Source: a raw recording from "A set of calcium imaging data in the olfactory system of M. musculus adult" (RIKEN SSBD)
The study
In vivo two-photon GCaMP imaging (Olympus FV1000) of the adult mouse olfactory system, from sensory neurons to mitral/tufted cells. The collection was made to compare activity during nasal airflow (natural breathing, artificial sniffing or continuous flow) and during odors at several dilutions.

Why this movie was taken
It is one trial of a series pairing guaiacol or acetophenone with periodic or continuous airflow. Here it is guaiacol 1:1000 with continuous airflow (both inferred from file labels); the odor itself may be pulsed. The signal is from mitral/tufted cells, inferred to be dendrites in glomeruli; GCaMP variant not recorded. Both panels show the same 509 x 24 µm strip, 0.66 µm per pixel. Top: gray fluorescence, lightly smoothed. Bottom: dF/F against the mean of 47-52 s, 4 µm blur: black no change, red +30%, yellow +80%, white +150% or more, blue -25%, cyan -50%. 207 frames, 0.106 s apart, each the mean of 3 scans, cover 47.0-68.8 s of a 76 s recording. Odor onset is not recorded; about 54 s is inferred from sampled trials of the series. No motion or bleaching correction; detector offset not subtracted. No individual structure is labelled.

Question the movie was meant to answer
Does mitral/tufted calcium change around odor delivery under continuous airflow, and if so where, when and in what direction?

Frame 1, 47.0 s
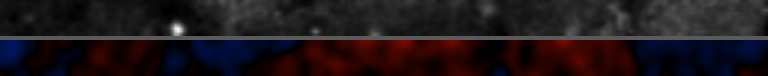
Mitral and tufted cells are the output neurons of the olfactory bulb. Each usually sends one apical dendrite into a single glomerulus, where its tuft receives glutamate from sensory axons that share one odorant receptor. Periglomerular and short-axon cells shape that input and can suppress it, so an odor can raise calcium in some glomeruli and lower it in others. GCaMP reports this calcium, a slow proxy for depolarization and spiking. Sensory neurons can also respond to airflow itself, and breathing normally paces the bulb. Continuous flow should weaken that pacing, and the trial asks what guaiacol adds.

The network is now in its pre-odor state, probably about 7 s before delivery, and it is not silent. Calcium sits slightly above its baseline mean in two broad central territories, roughly 90 and 140 µm wide, and slightly below it in several others. One of these boundaries coincides with the edge of a brighter, finely textured neuropil patch, as expected if neighbouring glomeruli fluctuate separately, though no glomerulus is labelled. The compact bright spot, several micrometres across, may be a soma or thick dendrite; its resting brightness does not show that it is active. These weak deviations belong to the baseline window itself, so they reflect spontaneous or airflow-driven activity, or slight tissue movement, rather than an odor response.

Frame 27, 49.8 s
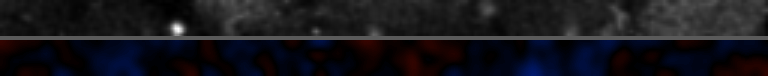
The bulb remains in its pre-odor state, and calcium in the mitral/tufted dendrites wanders around baseline with no lasting rise or fall. The larger central territory dips nearly 10% below its mean by about 48.0 s, recovers, then makes its largest rise, about 10% above baseline, at 49.3-49.6 s before settling near baseline. The bright neuropil patch at one end has its own brief rise of similar size near 48.3 s, while the centre is still near or below its mean. Because territories rise at different moments, and the central one reappears with a similar border beside textured neuropil, each is probably a group of tufts sharing local input, perhaps a glomerulus.

The compact bright spot and fine processes hold their positions, which argues against sideways movement as the main cause, though small focus shifts remain possible. Spontaneous sensory input, airflow or residual breathing could drive these swings; their rhythm cannot be judged here. They set the noise level that an odor response must exceed.

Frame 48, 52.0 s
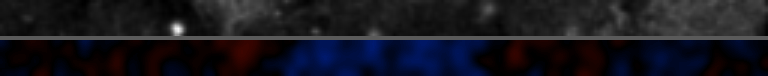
The bulb is still in its pre-odor state, about 2 s before the inferred onset, but its dendrites now show their largest spontaneous swing so far. Calcium in the brighter neuropil patch between the compact bright spot and the centre, called here the patch beside the spot, climbs to roughly 10-20% above baseline at 51.7 s, while the textured neuropil at the far end rises more weakly from about 51.2 s. Both are back near baseline by 52.0 s, when the roughly 130 µm central territory drops about 10% below its mean.

A brief synchronous burst of sensory input, from airflow or residual breathing, could drive tufts in both patches. The central dip might then reflect lateral inhibition, or simply the decay of its own weaker activity: the same territory rose at 50.2 s and was low again by 50.5 s. Loss of the signal within about 0.3 s is quick for GCaMP, so a small focus shift may contribute, although the fine processes stay in place. A single brief rise of this size therefore cannot count as an odor response.

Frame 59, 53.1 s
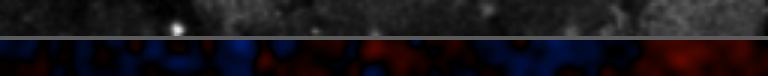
The bulb is still fluctuating without a sustained response, just before the inferred odor onset. The central dendritic territory rises slightly at 52.2 s, dips, then reaches roughly 10% above baseline at 52.9 s before losing most of that by 53.1 s. The textured neuropil at the far end peaks at other moments, 52.5 s and again at 53.0-53.1 s. Each region thus rises twice about 0.5-0.7 s apart, out of step with the other.

Such spacing would fit input paced by residual breathing, and glomeruli are known to differ in respiratory phase, but two cycles cannot establish a rhythm. The patch beside the compact bright spot rises along with the centre at 52.2 and, more weakly, at 52.9 s, which weakens my earlier suggestion that the centre is inhibited when that patch is active. Falls within about 0.2 s are fast for GCaMP, so rocking of the tissue through focus remains a serious alternative.

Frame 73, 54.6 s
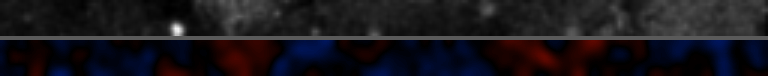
The dendrites pass the inferred odor onset, about 54 s, with no response that stands out from their earlier swings. The patch between the compact bright spot and the centre drops roughly 10% below baseline at 53.7 s, recovers by 53.9 s, dips slightly at 54.2 s, then rises weakly at 54.4 s. The centre peaks at about 10% at 54.2 s and loses it by 54.4 s. By 54.6 s the patch stays weakly raised, and the territory between the centre and the far neuropil has been slightly raised for two samples, but neither has lasted long enough to credit to guaiacol.

The far neuropil rises at 53.8 and 54.4 s and falls in between, so its last four peaks lie about 0.5-0.7 s apart. Breathing could act through sensory input or by rocking the tissue through focus, but the spacing is too loose and the rises too small to show a periodic drive. Odor travel, transduction and GCaMP's rise could delay a response, so its absence here is not evidence against one.

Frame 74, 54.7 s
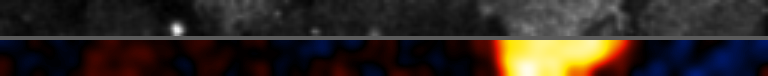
One group of mitral/tufted dendrites now responds strongly, about 0.7 s after the inferred onset, making this the first credible guaiacol response. Calcium in the territory between the centre and the far neuropil jumps from weakly raised to roughly 80-150% above baseline in about 0.1 s, several times any earlier swing. The active area is about 85 µm wide with sharp, partly curved edges, as expected of one glomerulus. The compact bright spot stays put and the other regions remain within their usual range, so a shift in focus is an unlikely cause.

Sensory axons sharing a guaiacol-sensitive receptor probably release glutamate here together, making the tufts depolarize and fire in a burst. In other work, spillover and electrical coupling help synchronize cells of one glomerulus, which would fit so abrupt a rise. The weak elevation at 54.6 s may have been its start. The far neuropil's dip of about 10% is too small to call inhibition.

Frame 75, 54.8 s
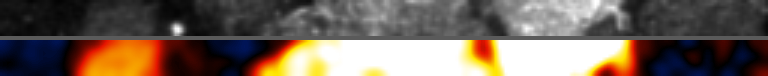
Guaiacol now recruits a second and third group of mitral/tufted dendrites, about 0.1 s after the first. Calcium in the central territory, about 140 µm wide, goes from baseline to around 150% above it in one frame, while a dim territory beyond the compact bright spot, on its side away from the centre, rises to roughly 50-60%. The brighter patch between that spot and the centre, which fluctuated before the odor, stays at baseline. The first territory also climbs to about 150% or more, so its burst is still building. A darker gap about 10 µm wide, probably the cell-rich rim between glomeruli, rises much less, which supports separate units rather than one spreading wave.

The same order, neighbour first, appears in a repeat guaiacol trial of this series, so the lag is probably real although sampling is too coarse to measure it precisely. Glutamate input to mitral/tufted tufts is known to start at different latencies in different glomeruli for the same odor (PMC8059884). Receptors with higher affinity, or sensory neurons reached earlier, would fire their tufts sooner.

The far neuropil stays near baseline and its earlier dip has faded, so it shows neither excitation nor inhibition. Its silence, with the bright spot fixed, argues against a general focus shift.

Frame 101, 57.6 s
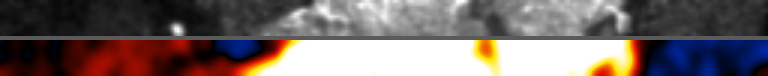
Guaiacol now drives the tufts in a regular train of bursts, not one steady plateau. The centre and its neighbour toward the far neuropil peak together at about 55.0, 55.6, 56.2, 56.8 and 57.4 s, 0.60 s apart, and the 57.6 s frame falls just after the fifth peak. Saturated dF/F hides this, but raw fluorescence shows calcium swinging in the centre from roughly +350% at the peaks to +200% in the troughs. Each pulse therefore arrives before the tufts have cleared the last one.

The dim territory beyond the compact bright spot follows the same beat and clears almost fully between pulses. Its peaks shrink from about +60% to +40%, as weakening receptor drive, synaptic depression or growing inhibition would produce.

The beat is absent before the odor, and it recurs at 0.60 s from the first burst in other trials of the series, so the apparatus probably delivers odor in pulses. Free breathing would hardly keep such time. Mitral/tufted cells elsewhere follow odor pulses up to 20 Hz (PMC9145232).

The far neuropil falls below baseline, reaching -10 to -15% just after each peak and partly recovering in the troughs. The decrease returns with every pulse and exceeds single pre-odor dips. It could reflect lateral inhibition or loss of tonic sensory input.

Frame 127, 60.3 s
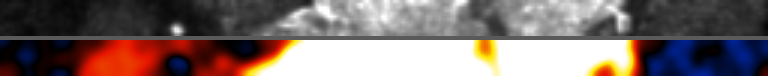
Guaiacol pulses keep driving the two strong dendritic territories with little adaptation. Bursts follow at about 58.0, 58.6, 59.2 and 59.8 s, and the 60.3 s frame catches the next one rising, the tenth since onset. The centre's peaks have slipped by only about 5% of the first and its neighbour's by about 10%, so sensory axons still release glutamate almost as strongly at each pulse. The deep dimming at 59.0 s is one of the regular troughs between pulses, when calcium is partly cleared.

The dim territory beyond the compact bright spot keeps the same beat, but its peaks are now near +30% and fall almost to baseline in between. It has lost about half its first response, so a weakly driven glomerulus runs down more than strongly driven ones here. Its return at every pulse makes it a genuine responder.

The far neuropil still dips to about -10 to -13% after most peaks and comes back toward baseline in most troughs. Its fall lags the centre's peak by less than 0.1 s, so inhibition or withdrawn input must act quickly. A repeat guaiacol trial shows the same decrease, which makes chance focus movement unlikely. Rocking locked to the air pulses is harder to exclude, although tissue texture shows no matching sideways shift.

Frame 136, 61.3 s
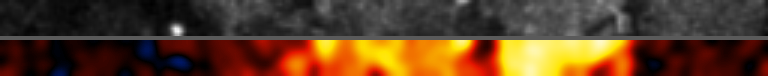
The guaiacol pulse train has probably ended, because the burst due near 61.0 s never comes in the centre. The tenth pulse peaks at 60.4 s, after which both strong territories fall without the usual recovery: by 61.2 s each is down to about +70%, well below every earlier trough. Sensory axons release less glutamate, tuft firing drops, and pumps and buffers remove calcium. The neighbour toward the far neuropil then turns upward, reaching about +100% at 61.3 s, while the centre continues to fade to about +60%. The neighbour therefore still receives some excitation, or its cells rebound on their own.

The dim territory beyond the compact bright spot falls from about +30% to baseline by 60.8 s and stays there, missing the same pulse.

The far neuropil rises from about 10% below baseline to about 10% above it by 60.9 s, just as the drive stops, then eases. Release from lateral inhibition would explain the overshoot, and so would returning tonic input. In other work, suppressed mitral/tufted calcium nearly always came with suppressed glutamate input (PMC8059884), so reduced sensory release must be taken seriously. The bright spot holds steady, so general light loss is unlikely.

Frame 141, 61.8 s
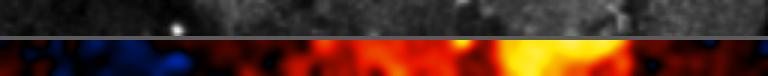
The two strong dendritic territories now part ways as guaiacol's drive fades. The centre falls steadily from roughly +60% to +30% without recovering, as expected when tuft firing drops and calcium is cleared. Its neighbour toward the far neuropil roughly doubles its signal to about +125-130% at 61.4-61.5 s, then declines to roughly +75% by 61.8 s. The neighbour therefore had a fresh burst of excitation of its own. This burst peaks about 1.1 s after the last odor pulse and does not fit the 0.60 s beat, so it is probably not another pulse of the same train. A repeat guaiacol trial shows a similar rebound there at nearly the same delay, so chance is unlikely; leftover odor, a flow change at odor end or rebound firing could cause it. This territory also fired first, so first on and last off would fit a more guaiacol-sensitive receptor.

A small bright structure in the gap between them, perhaps a soma or thick dendrite, loses its calcium more slowly than the centre, so it does not simply follow it.

The patch between the compact bright spot and the centre and the far neuropil stay near baseline. The dim territory beyond that spot slips about 5-10% below it, too little to call inhibition.

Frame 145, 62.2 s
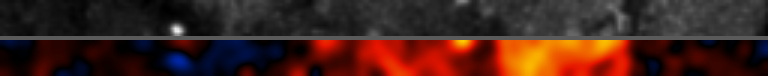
The mitral/tufted tufts are now mostly clearing calcium, with no clear new burst of guaiacol-driven input. The neighbour toward the far neuropil falls from roughly +80-100% to about +60-70% by 62.0 s, then almost levels off through 62.2 s. The centre slips only slightly, to about +25-35%, with its margin toward the compact bright spot fading most. A fast fall that slows is what extrusion, buffering and GCaMP unbinding would produce once firing drops, but weak remaining sensory input could also hold calcium up.

The small structure in the gap fades more slowly than the neuropil, staying near +65-75%. If it is a soma or thick dendrite, its smaller surface for its volume could slow calcium removal.

The patch beside the compact bright spot dips about 10% below baseline in places by 62.2 s, while the far neuropil stays near baseline. Both are within pre-odor swings, so neither shows post-odor inhibition.

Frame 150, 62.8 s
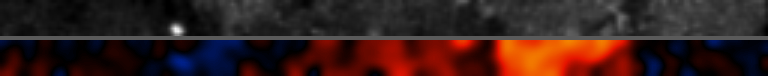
The mitral/tufted tufts keep clearing calcium, but the neighbour toward the far neuropil does so more slowly than the rest, so weak excitatory input probably still reaches it. Its calcium eases from about +60-70% to +50-55%, with a near-plateau from 62.5 s, while the centre slips from roughly +25-35% to about +20%, losing a larger share of its remaining signal. Lingering guaiacol at a more sensitive receptor would explain this and fits the neighbour's first-on, last-off order. Slower local calcium clearance is an alternative.

The small structure in the gap halves from about +70% to +35%, faster than the neighbour. This weakens my suggestion that a small surface for its volume slows its clearance; perhaps its firing simply stopped later than the centre's.

The far neuropil drops about 10% at 62.7 s but is mostly back by 62.8 s, too brief to call inhibition. The patch beside the compact bright spot likewise only flickers around baseline.

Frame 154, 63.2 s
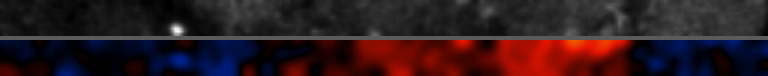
The neighbour toward the far neuropil now loses the weak excitation that was probably holding its calcium up. Its tufts leave their near-plateau and drop from about +50-55% to +25-30% within 0.4 s, most steeply between 62.9 and 63.0 s. Calcium that holds and then falls quickly is hard to explain by uniformly slow clearance, so this weakens that alternative and favours lingering guaiacol input that has now faded. The loss is uneven: the side facing the centre falls most, while the margin beside the bright branched process stays near +35-45%, perhaps because some tufts or a thick dendrite there fire longer.

The centre has almost stopped falling, staying near +20% with a small flicker at 63.0 s, so the two territories are converging. The small structure in the gap also holds, near +30-35%.

The patch beside the compact bright spot and, by 63.1-63.2 s, the far neuropil sit about 10% below baseline. These dips remain within pre-odor swings and do not establish inhibition.

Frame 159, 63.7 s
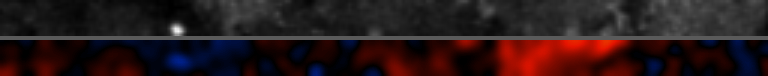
The centre is losing the last of its guaiacol response, while its neighbour toward the far neuropil keeps a small calcium elevation. The centre's tufts slip from about +20% to roughly +5-10%, with patches at baseline by 63.4 s, so clearance there is almost complete. The neighbour stops falling and stays near +25-35%, and its side facing the centre lifts briefly to about +40% at 63.5 s. Continued weak input probably balances its calcium removal. This corrects my last note: its excitation had not clearly ended, and the two territories are separating again rather than converging. Within the neighbour, the margin beside the bright branched process eases to about +30%, so the earlier idea of longer firing there is weakened.

The far neuropil goes from about 10% below baseline to slightly above it at 63.4-63.6 s, then settles, like its pre-odor swings. Tissue around the compact bright spot stays about 10% low, too little to establish inhibition.

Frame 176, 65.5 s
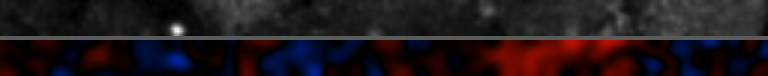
The neighbour toward the far neuropil is now the only territory with a clear guaiacol after-response, and it fades unevenly, with one fresh rise on the way. Its tufts sink from about +20% on average to near +10% by 64.7 s, then more than double to about +27% within 0.3 s at 65.0 s before falling back to +10-13% by 65.5 s. Clearance alone cannot raise calcium, so some of these mitral/tufted cells probably receive a brief excitatory input, perhaps from lingering odor, or fire a spontaneous burst. The rise is strongest along an oblique band inside the territory, perhaps a subset of tuft branches holding more calcium. The centre slips from about +4% to baseline by 65.2 s, so calcium can be cleared fully in this time. In acetophenone trials of the series the neighbour itself is back near baseline about 0.5-1 s after the last pulse, which argues against slow clearance in its own tufts as the cause of this tail.

The far neuropil dips at 64.0-64.4 s and rises slightly at 64.9 s, when the patch beside the compact bright spot also rises briefly; both remain within pre-odor swings. The persistent dip hugging one edge of that spot is better explained by slight drift than by inhibition.

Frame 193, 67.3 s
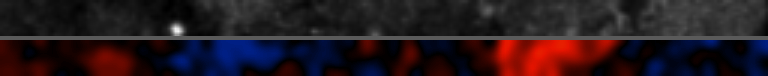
The neighbour toward the far neuropil regains calcium again instead of finishing its decay, so some of its mitral/tufted cells probably still receive excitatory input. Its tufts rise from about +10% on average to +17% at 66.2-66.4 s, ease, then reach roughly +20% at 67.3 s, with local peaks near +30%. With the rise at 65.0 s, this makes repeated small recoveries rather than one decaying tail, which clearance alone, however slow, cannot produce. Lingering guaiacol, persistent depolarization or renewed airflow-driven input could supply the drive. The rise is strongest on the side facing the centre and along the oblique band, while part of the territory near the branched process stays around baseline, so not all tuft branches share it equally.

The centre remains near baseline. The patch beside the compact bright spot dips about 10% at 66.2 and 67.3 s, when the neighbour is high. Lateral inhibition could link them, but two small coincidences do not establish it, and slight rocking through focus could produce opposite changes. The dim territory beyond the spot flickers up by about 7% at 67.3 s, too briefly to count as a renewed response. The far neuropil flickers on both sides of baseline.

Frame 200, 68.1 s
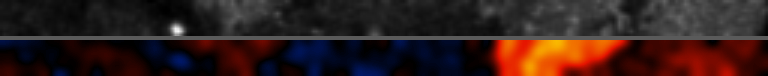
The neighbour toward the far neuropil receives a new burst of excitation, its strongest calcium rise since the guaiacol response faded. Its tufts first drop from about +30-35% to +20-25% by 67.7 s, then climb through +40-50% at 68.0 s to roughly +50-70% at 68.1 s. The rise is strongest along the oblique band but spreads to weaker branches between it and the branched process, so more of the tuft is recruited. Residual guaiacol carried by a breath or airflow change could drive this sensitive glomerulus; spontaneous bursting is an alternative. A second odor pulse seems less likely because the centre stays near or slightly below baseline, but it could still follow.

The far neuropil also rises, to about +15-20%, and the patch beside the compact bright spot is slightly raised. Both remain within pre-odor swings, but neither dips as the neighbour peaks, which weakens my suggestion that this territory inhibits the patch. The far neuropil's earlier dips could still depend on the centre's activity.

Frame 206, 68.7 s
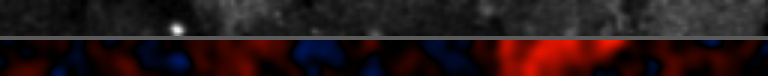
The neighbour's burst was brief: its tufts are already clearing the calcium, falling from roughly +50-70% to +30-40% by 68.4 s. A small partial recovery at 68.5-68.6 s, along the oblique band, fades to about +25-35% by 68.7 s, close to the level before the burst. Firing probably stopped soon after 68.1 s, leaving weak, fluctuating input that still favours those branches. The centre stays at or slightly below baseline for another 0.6 s, which further weakens the idea of a second odor pulse train, since both territories fired within about 0.1 s of each other at onset. Lingering guaiacol or spontaneous bursting remains possible.

The far neuropil eases from about +15-20% to +5-10%, and the patch beside the compact bright spot stays only slightly raised.

Over the trial, ten calcium bursts at 0.60 s intervals followed the inferred odor onset, strong in two territories and weaker in the dim territory beyond the spot, and only the neighbour kept a clear after-response. The far neuropil's calcium fell during the train and recovered when it ended. That decrease is established here, but whether local inhibition or reduced sensory input caused it is not.

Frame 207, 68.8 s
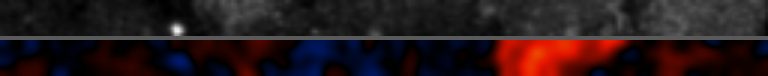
The neighbour toward the far neuropil is still weakly excited as the movie ends, and its calcium turns up again instead of continuing to clear. Its tufts rise by about 5-10% of baseline in this last step, mainly along the oblique band and on the side facing the centre, the same branches that led the earlier rebounds. Clearance alone cannot raise calcium, so if this is more than flicker, those branches probably receive fresh input, and my suggestion that firing stopped soon after 68.1 s is weakened. The rise is small, however, and no later frame can confirm it.

The territory's late peaks, near 67.4, 68.1 and 68.5 s, are unevenly spaced, so they show neither the 0.60 s beat of the odor pulses nor a steady breathing rhythm. A repeat guaiacol trial also keeps this territory raised and climbing at its end, with peaks at other moments. A lasting weak excitation with irregular bursts fits both trials, whether from lingering guaiacol or from the cells themselves.

The centre stays close to or slightly below baseline, and the far neuropil remains only slightly raised, so the after-response is still confined to one territory.

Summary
Mitral and tufted cells carry the olfactory bulb's output. Their apical tufts receive glutamate from sensory axons sharing one receptor, and local interneurons shape that input. From 47.0 to about 54.6 s, calcium in several dendritic territories, probably glomeruli, wandered within about 10-20% of baseline. At 54.7 s the territory beside the far neuropil jumped to +80-150%. By 54.8 s the centre reached about +150%, and a dim territory beyond the compact bright spot +50-60%. All three then fired in ten bursts 0.60 s apart, until 60.4 s. The two strong ones swung between roughly +300-360% and +160-250%, with only about 10% adaptation; the dim one cleared almost fully between bursts and lost half its amplitude. The far neuropil fell about 8% on average, up to 15% just after peaks, and rebounded to +10% at 60.9 s. No burst followed in the centre, which fell to about +30% by 61.8 s and baseline by 65.2 s. Its neighbour rebounded to about +130% at 61.5 s, decayed slowly with small recoveries, and peaked again at +50-70% locally at 68.1 s.

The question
Yes. Mitral/tufted calcium rises soon after the inferred onset, in discrete territories: strongly in two (54.7 and 54.8 s) and weakly in the dim one. The 0.60 s bursts last about 6 s. The period matches that of the artificial sniffs in the periodic trials and recurs across trials, so odor was probably pulsed even though airflow was continuous. Calcium falls in the far neuropil during the same 6 s; the decrease exceeds pre-odor dips, follows the pulses and recurs in a repeat guaiacol trial, and is deeper, about 20%, with acetophenone. Sharp borders and stable texture argue against a general focus shift, though rocking locked to the air pulses is not excluded. Only the first territory keeps an after-response. Odor timing and identity are inferred, and without an airflow-only control the movie cannot separate guaiacol from any flow change made with it. The unsubtracted offset limits amplitude comparisons.

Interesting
1. The first territory to fire is the last to decay. It rebounds about 1 s after the last pulse and keeps a weak, irregular tail; a repeat guaiacol trial shows both, whereas with acetophenone it is back near baseline within about 1 s. A guaiacol-sensitive receptor detecting lingering odor could explain this; persistent depolarization is an alternative. Confidence in the pattern is high, in the cause low to moderate. Test with a dilution series, an odor sensor and glutamate imaging of the input.

2. The rebounds favour an oblique band and the side facing the centre. Sister cells sharing one glomerulus may differ in excitability or inhibition, or the band may simply hold more labelled dendrite. Confidence is low to moderate. Test by sparse labelling of mitral and tufted cells separately, with repeated trials.

3. The far neuropil is suppressed with each pulse and overshoots when the train ends. Short-axon cells, which release GABA and reach many glomeruli (PMC7304284), could link the territories. However, suppressed mitral/tufted calcium elsewhere nearly always came with reduced glutamate input (PMC8059884), so lower tonic sensory release is at least as likely. Confidence in the decrease is fairly high, in its cause low. Test with glutamate imaging, a calcium-independent reference fluorophore and local GABA-receptor block.

